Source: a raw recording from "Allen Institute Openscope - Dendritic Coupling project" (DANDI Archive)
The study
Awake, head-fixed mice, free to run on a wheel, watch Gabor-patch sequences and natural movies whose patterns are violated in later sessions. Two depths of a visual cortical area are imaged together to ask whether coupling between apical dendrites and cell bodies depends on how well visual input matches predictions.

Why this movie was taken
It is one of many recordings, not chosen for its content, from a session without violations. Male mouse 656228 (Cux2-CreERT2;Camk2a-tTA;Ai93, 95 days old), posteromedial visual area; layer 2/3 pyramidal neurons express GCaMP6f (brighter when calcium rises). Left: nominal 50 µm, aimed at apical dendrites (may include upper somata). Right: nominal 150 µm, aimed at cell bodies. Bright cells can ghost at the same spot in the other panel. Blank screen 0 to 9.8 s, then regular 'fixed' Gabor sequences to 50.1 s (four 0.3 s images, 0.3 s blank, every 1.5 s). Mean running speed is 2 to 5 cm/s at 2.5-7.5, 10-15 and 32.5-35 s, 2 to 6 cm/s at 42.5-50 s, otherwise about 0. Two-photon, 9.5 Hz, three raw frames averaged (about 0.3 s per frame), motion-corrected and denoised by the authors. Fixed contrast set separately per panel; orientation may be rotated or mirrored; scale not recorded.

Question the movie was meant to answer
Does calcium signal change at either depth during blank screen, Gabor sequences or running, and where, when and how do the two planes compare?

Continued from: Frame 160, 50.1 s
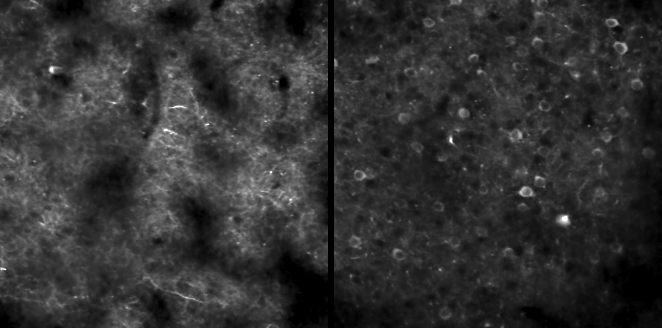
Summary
Layer 2/3 pyramidal neurons integrate input in dendrites and spike from their cell bodies. Both processes admit calcium, which GCaMP6f reports. Here activity came as sparse, mostly brief transients in single cells and branches, over a weak neuropil signal that rose and fell in both planes together. The bright deep neuron flared at 1.6, 13.6, 24.3 and 45.1 s. Each time its basal dendrites and one shallow branch lit with it, faintly at 13.6 s, suggesting bursts that invade much of one neuron's tree. Apical branches around the central vessel gap and a deep crescent brightened together at 6.9, 8.5 and 49.5 s, and were fading at 50.1 s. The deep edge soma surged with the same pair of shallow branches near 4.4, 9.8, 12.0, 24.0, 33.1 and 43.8 s, and weakly at 29.9 s. Other shallow dendrites lit with no clear deep partner (14.8, 35.3 s). The upper soma had longer bouts, notably from 14, 34 and 44 s, and its probable dendrites cleared calcium before it did.

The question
Calcium changes at both depths under the blank screen, during Gabors, and in running and resting periods. Large changes are confined to sparse cells and branches. Gabor onset brought no population-wide rise, and neither plane's neuropil showed a clear 1.5 s rhythm, though weak or cell-specific locking could be missed.

Running went with a weak, diffuse neuropil rise in both planes, up to about a tenth of its displayed level at the fastest running (45 to 47.5 s), and with more active deep somata. But the neuropil also rose at rest (37.8 s), and two other recordings from this dataset that include running show no such link, so it is an association here, not a rule. Neuropil modulations are known to be coherent over at least 200 µm in primary visual cortex (PMC5519560).

The planes repeatedly rise and fall together at non-matching spots: bright deep neuron and shallow branch, crescent and vessel-gap branches, edge soma and its two branches. These pairings recur far more consistently than chance alignment would give, at rest and during running for the first and third. At other times one plane acts without an evident partner (14.8, 38.1 s). In layer 5 neurons of primary visual cortex, soma and tuft are strongly coupled regardless of visual stimulation or locomotion (PMC6974354); these few cells are compatible with that. Without visible trunks, and with about 0.3 s per frame, neither identity nor causal order is established. Violations of prediction were not tested.

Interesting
1. Dendrites lost calcium before their somata. The bright deep neuron's basal branches faded by 25.2 and 45.7 s while its soma stayed saturated, and the upper soma's processes led its decline around 36 and 47.9 s. The bright neuron's ghost, less clipped than the soma, also outlasted the dendrites, so saturation alone is unlikely to explain it. Faster extrusion in thin processes or continued somatic firing could. I am fairly sure of the pattern and unsure of the cause. Unsaturated imaging with simultaneous electrophysiology would test it.

2. The forked shallow dendrite reached its largest signal at 30.3 to 30.9 s, just after only a modest rise in the edge soma, yet stayed dark at 12.0 and 24.0 s when that soma fired more strongly. It could belong to another cell, or amplify its input with a dendritic spike. I am sure of the events and cannot choose between these causes. Volumetric imaging of sparsely labelled, traced neurons would separate them.

3. The edge soma, round soma and shallow branches fired together near 4.4, 9.8, 12.0, 33.1 and 43.8 s, all in or close to running; at 4.4, 12.0, 33.1 and 43.8 s a second set of neurites followed within about a second. At rest (24.0, 29.9 s) the edge soma and branches fired without the round soma. This could be a small recurrent ensemble recruited with arousal. My confidence is moderate that the order repeats and low about the cause. Longer recordings compared with finely timed running and pupil size would test it.

